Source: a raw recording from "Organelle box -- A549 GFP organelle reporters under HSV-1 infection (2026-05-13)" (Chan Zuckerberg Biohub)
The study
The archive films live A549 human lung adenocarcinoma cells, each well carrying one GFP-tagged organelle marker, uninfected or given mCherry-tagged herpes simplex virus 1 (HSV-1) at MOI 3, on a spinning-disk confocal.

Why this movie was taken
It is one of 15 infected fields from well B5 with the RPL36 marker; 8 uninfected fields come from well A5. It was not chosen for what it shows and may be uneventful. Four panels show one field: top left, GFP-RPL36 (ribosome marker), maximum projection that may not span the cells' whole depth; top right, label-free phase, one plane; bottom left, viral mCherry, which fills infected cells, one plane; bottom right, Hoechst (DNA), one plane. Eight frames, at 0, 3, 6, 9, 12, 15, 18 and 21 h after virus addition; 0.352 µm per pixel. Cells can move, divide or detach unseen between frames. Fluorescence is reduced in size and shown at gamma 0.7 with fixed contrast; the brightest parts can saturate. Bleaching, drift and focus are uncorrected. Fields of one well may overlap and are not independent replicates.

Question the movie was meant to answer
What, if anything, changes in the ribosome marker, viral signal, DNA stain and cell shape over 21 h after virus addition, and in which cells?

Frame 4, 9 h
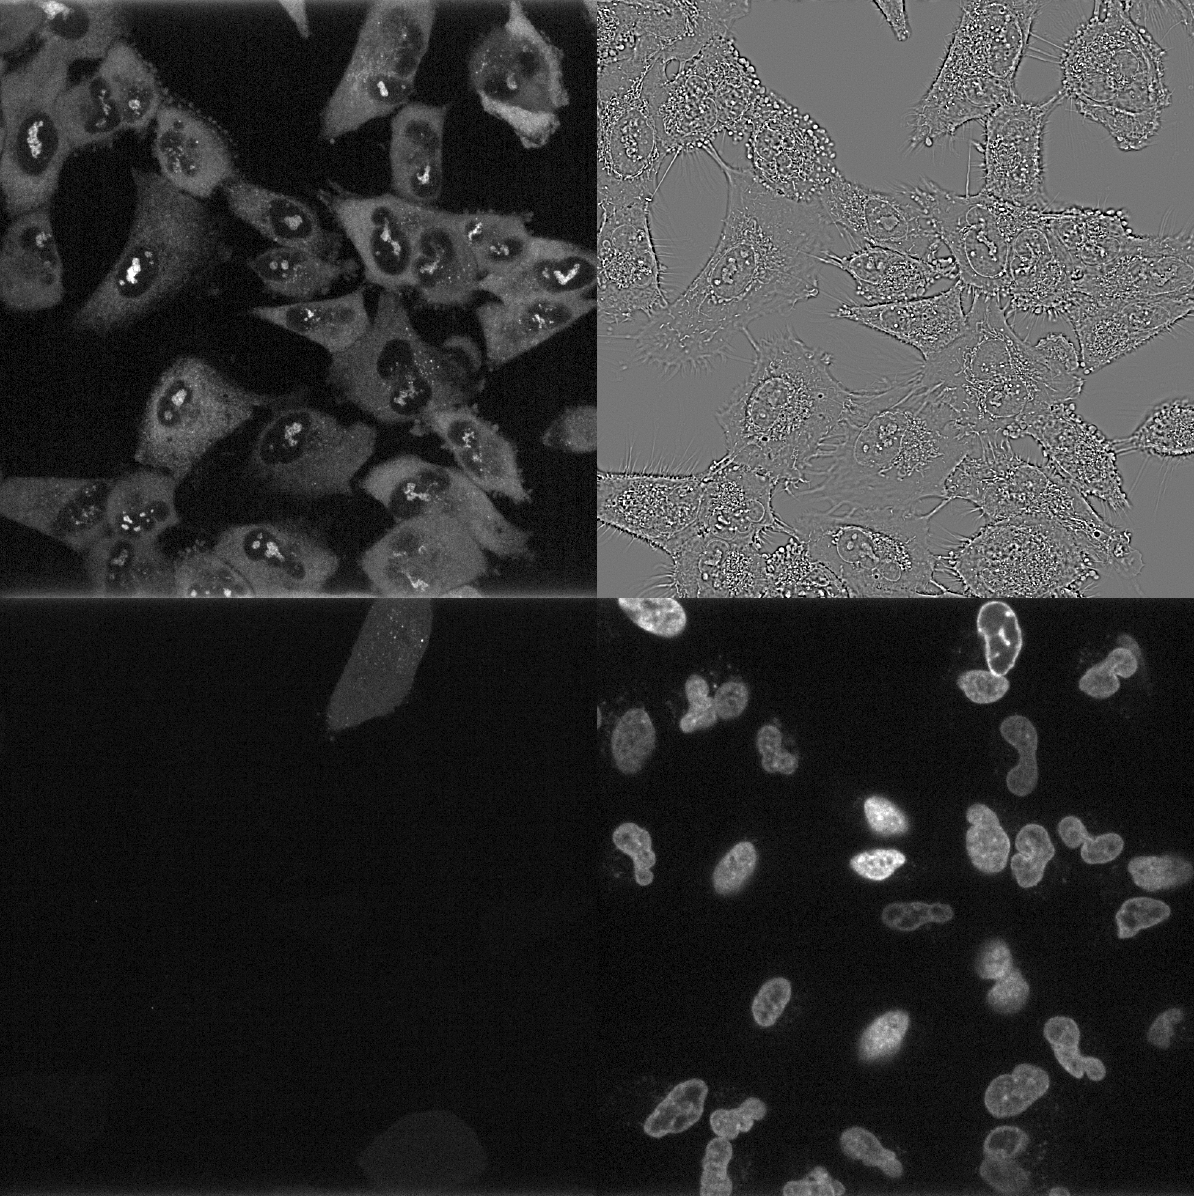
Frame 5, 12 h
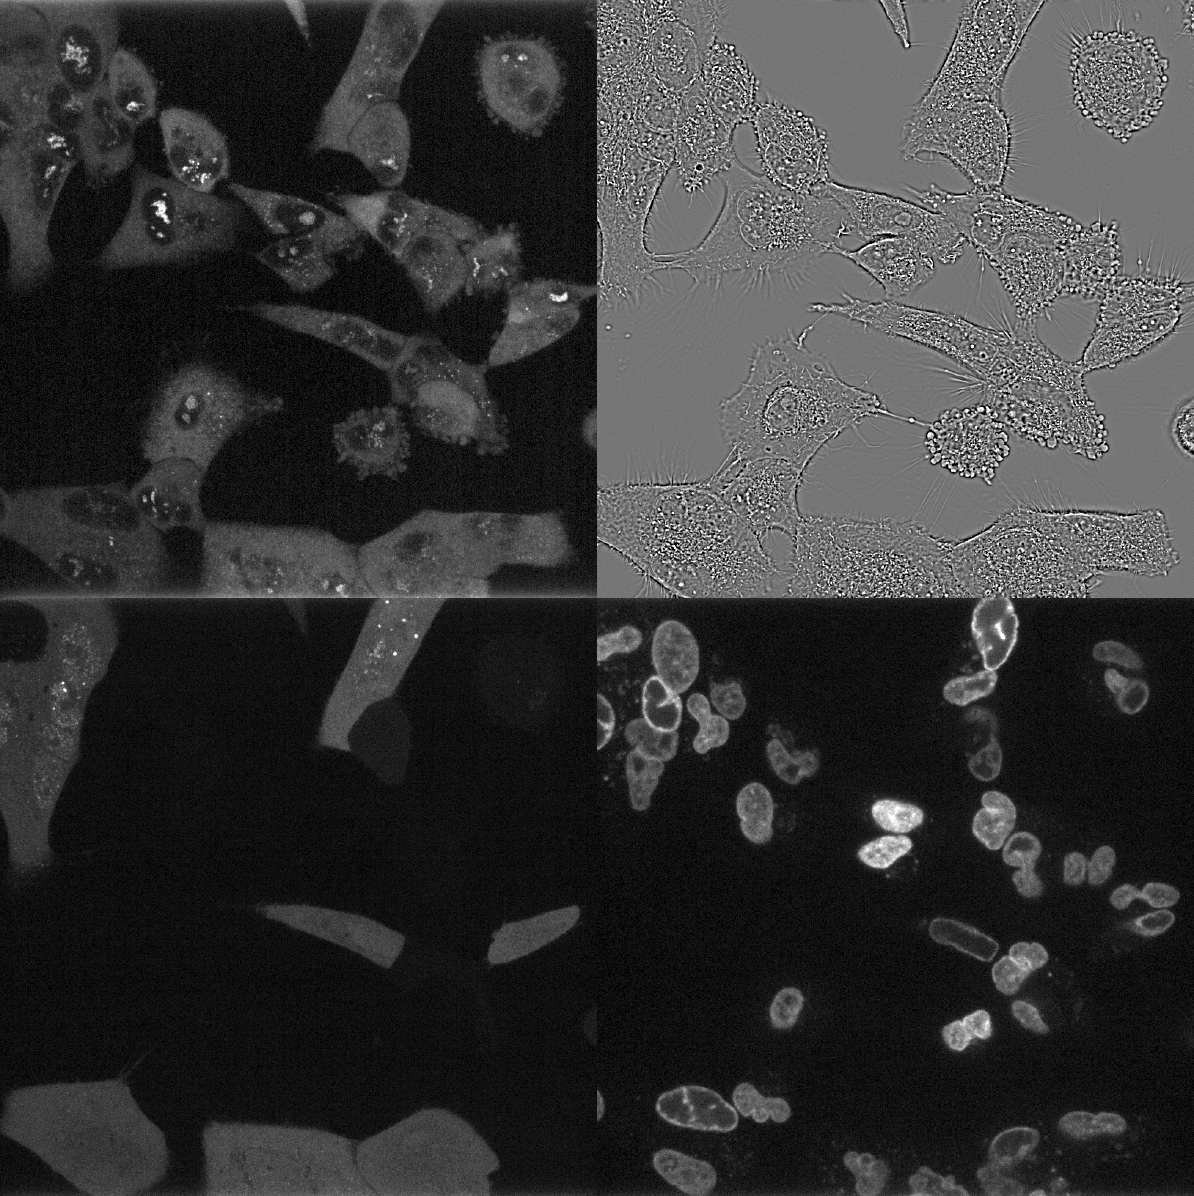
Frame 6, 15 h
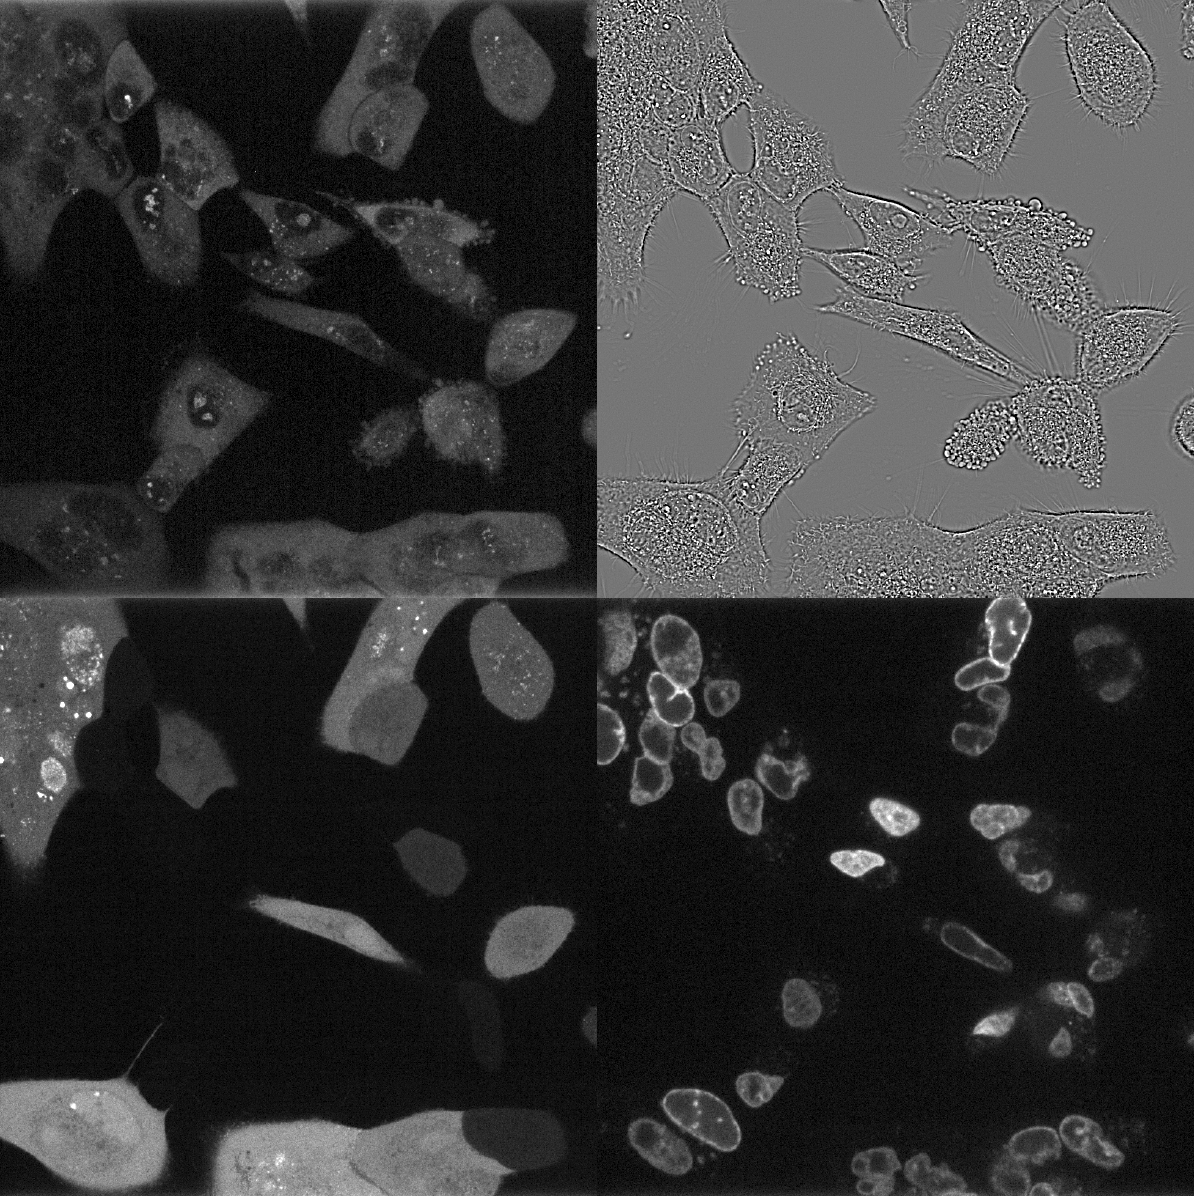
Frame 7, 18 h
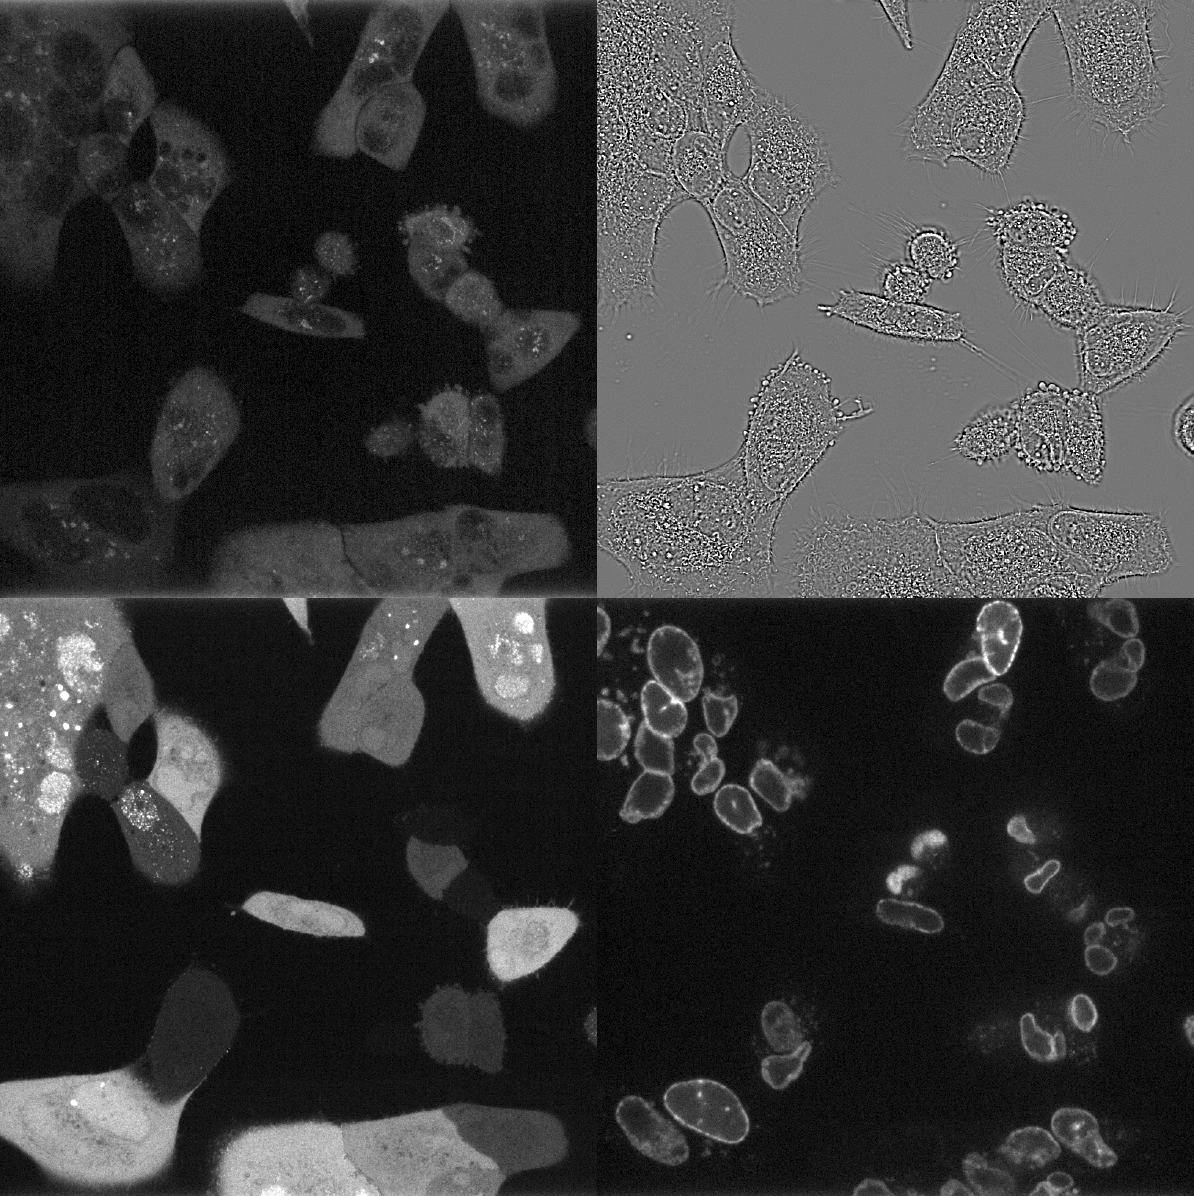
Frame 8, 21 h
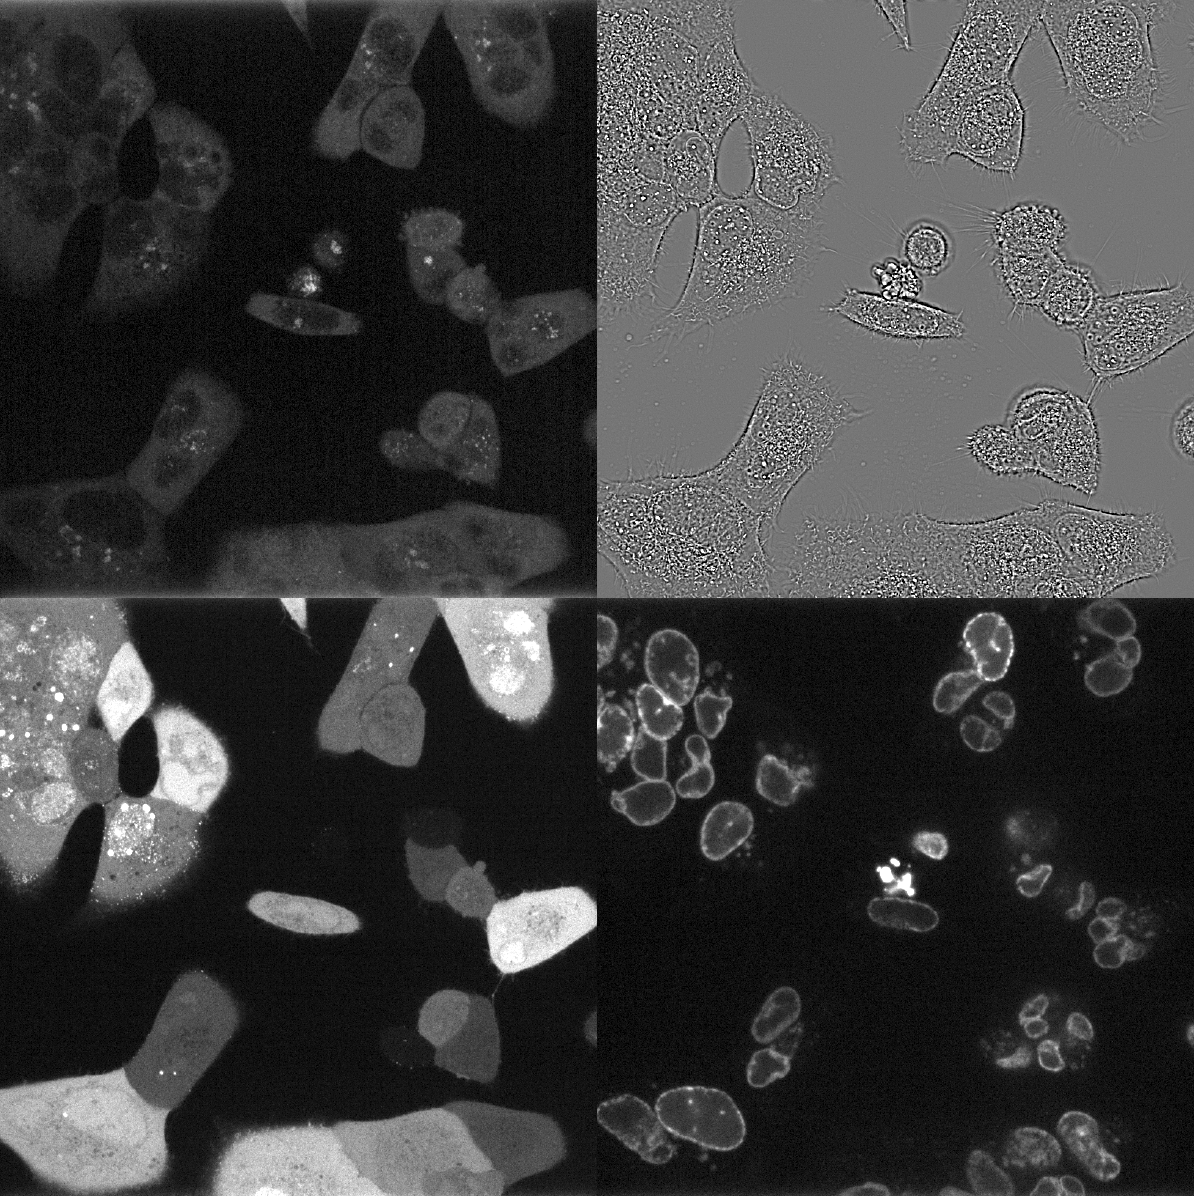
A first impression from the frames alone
Blebbing reverses, and cells become smooth as viral reporter rises. Seen: cells that bleb and round with faint or no mCherry at 9-18 h later have smooth outlines and brighter mCherry. The upper-right cell goes from blebbed at 12 h to a smooth oval at 15 h and a spread, bright cell at 18-21 h. Inference: blebbing may be a transient contractile stage of infection, or an aborted death programme later blocked by viral proteins. Its repetition in several cells makes a chance recovery less likely, but 3 h sampling cannot show continuous blebbing.

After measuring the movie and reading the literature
Some infected cells blister, then smooth again
In herpes-infected lung cells, 7 of 11 blistered cells whose fate could be read lost their surface blisters as the viral reporter brightened, while 4 did not; nobody has tested whether the virus causes either step.

Two tests limit this finding. The uninfected control partly fails it: in A5_7, blebbed islands at 0-3 h later flatten, so reversible blebbing is not special to infected wells. And no probe of contractility, apoptosis or early viral expression exists, so cause is untested.

What is seen is real. I followed 13 blebbed cells in three infected movies, chosen by eye; 11 have a readable outcome. Seven became smooth as mCherry rose, four did not, and the reader's lower-right pair remains unresolved. The upper-right cell, ringed with blebs at 9-12 h, is a smooth oval at 15 h; detected blebs fall from 10 to 0 as displayed mCherry climbs from 23 to 203 between 12 and 21 h. The upper-left cell, missed by the reader, is flat to 6 h, blebbed and dark at 9-12 h, and smooth and bright from 15 h. The exceptions matter: a B5_9 cell keeps its blebs from 6 to 21 h while its reporter rises, and a B5_6 cell blebs for hours and is then lost without brightening.

Rates along free cell edges agree in part. In B5_7 they are about 3 per 1000 px at 0-6 h, 10-12 at 9-18 h and 3 at 21 h. At 9-21 h dark edges exceed bright ones in B5_7 (12.6 vs 2.9) and B5_9 (12.9 vs 4.5), but B5_11 shows no such pattern: few blebs after 6 h, with faint edges lowest (1.0). Uninfected A5_7 ranges from 1.7 to 7.1 and A5_4 from 0 to 5.6. B5_6 overlaps the main field and is not a replicate; all infected fields come from one well.

The most telling cell cuts both ways. The B5_9 oval cell is blebbed at 0 h, before viral expression is likely, and smooth at 12 h, before its mCherry is visible (27 at 15 h). Blebbing therefore need not start with infection, and reporter brightness cannot be what ends it there.

I favour a transient blebbing phase linked to infection in part of the cells (about 50%), over ordinary edge-cell blebbing (28%), aborted apoptosis (12%), fusion or replacement (8%) and focus (2%). These are judgements. Single planes hide upper-surface blebs, but coexisting blebbed and smooth cells in one frame argue against a focus artefact.

No paper accompanies the data. The nearest opened is PMC5425256: vaccinia cells bleb and then respread under F11 and RhoC-ROCK. What remains new is only the sequence in these HSV-1-treated A549 cells, which limited searches did not find in print. Frames every few minutes with edge-matched uninfected cells would decide.

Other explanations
(1) Ordinary reversible blebbing of edge or poorly spread cells, unrelated to infection: about 28%. For: A5_7 islands; B5_9 cells blebbed at 0 h. Against: formerly flat B5_7 cells bleb at 9-18 h, a rise not seen in A5_7 or A5_4; yet retraction opens free edge in infected fields, and no matched control exists.
(2) Aborted apoptosis later blocked by viral proteins: about 12%. For: HSV can trigger and then block apoptosis (PMC3185536). Against: no nuclear fragmentation seen in the recovering cells, by eye, in one plane; no caspase or phosphatidylserine data.
(3) Replacement, or fusion with a bright neighbour that supplies both smooth outline and mCherry: about 8%. For: multinucleate bright masses; the oval cell touches a bright neighbour from 15-18 h, and the upper-right cell leaves the frame at the top. Against: the oval cell was smooth at 12 h while still isolated, and the upper-right cell is isolated at 12 h.
(4) Focus or phase reconstruction: about 2%.
Survivorship also lowers bleb rates on bright edges, since blebbers that die never brighten; it does not explain the 7 tracked changes.

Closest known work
Nearest, opened at selected passages: PMC5425256. Vaccinia makes HeLa and U-2 OS cells contract and bleb, maximal near 3 h 40 min, then respread; contraction needs F11 and RhoC-ROCK, and respreading follows loss of F11. Same: virus-linked blebbing followed by recovery. Differs: a poxvirus, earlier, fine time steps, mechanism tested.
PMC6249643 (opened at selected passages): label-free imaging of vaccinia, HSV-1 and rhinovirus; blebbing and shrink-recover cycles are described for vaccinia, and in the passages read HSV-1 is reported for refractive-index gradient, not bleb reversal.
PMC3185536 (opened at selected passages): review of HSV-triggered apoptosis and its prevention; blebbing appears as a mark of apoptosis with pro-apoptotic mutants.
PMC13431605 (abstract opening only): HSV-1 US3 and F-actin remodelling; a lead only.
Left as new: the same order of events, blebbed then smooth and reporter-bright, in 7 of 11 followed A549 cells given HSV-1, without a cause.

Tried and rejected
Data handling: the GFP maximum projection was not used. Phase and mCherry are single planes, so blebs on the upper surface are unseen and some could leave focus when a cell changes height; against a pure focus effect, blebbed and smooth cells share frames and smooth outlines are sharp. Gamma 0.7 and saturation mean mCherry values give order, not amount. Three-hour sampling can hide repeated cycles. Cell selection by eye may favour the pattern.
Measurements against the reading: B5_11 at 9-21 h has faint 1.0 below bright 3.0; bright exceeds mid in B5_6 (4.8 vs 2.3) and B5_9 (4.5 vs 3.6); B5_9 is already 9.1 at 0 h and rebounds from 4.3 to 7.1 at 18 h; A5_7 is 7.1 at 0 h, 5.8 at 15 h and 6.9 at 21 h (only 432 px), so uninfected edges can exceed infected bright ones; the 21 h dark infected class rests on 5 blebs. 
Rejected: B5_6 as a replicate (300-px overlap, ncc 0.25-0.26 against 0.04-0.07). Folder 'other7', of unidentified source, is not used, but the pooled uninfected lines of a check include it, so I quote A5_4 and A5_7 rows only. Edge mCherry is a local maximum, so a dark cell beside a bright one can be misclassed.
Corrected from my first version: a single smoothing rule for most cells, proof of spreading by area, and an unbroken nuclear match in the upper-right cell were stated too strongly.

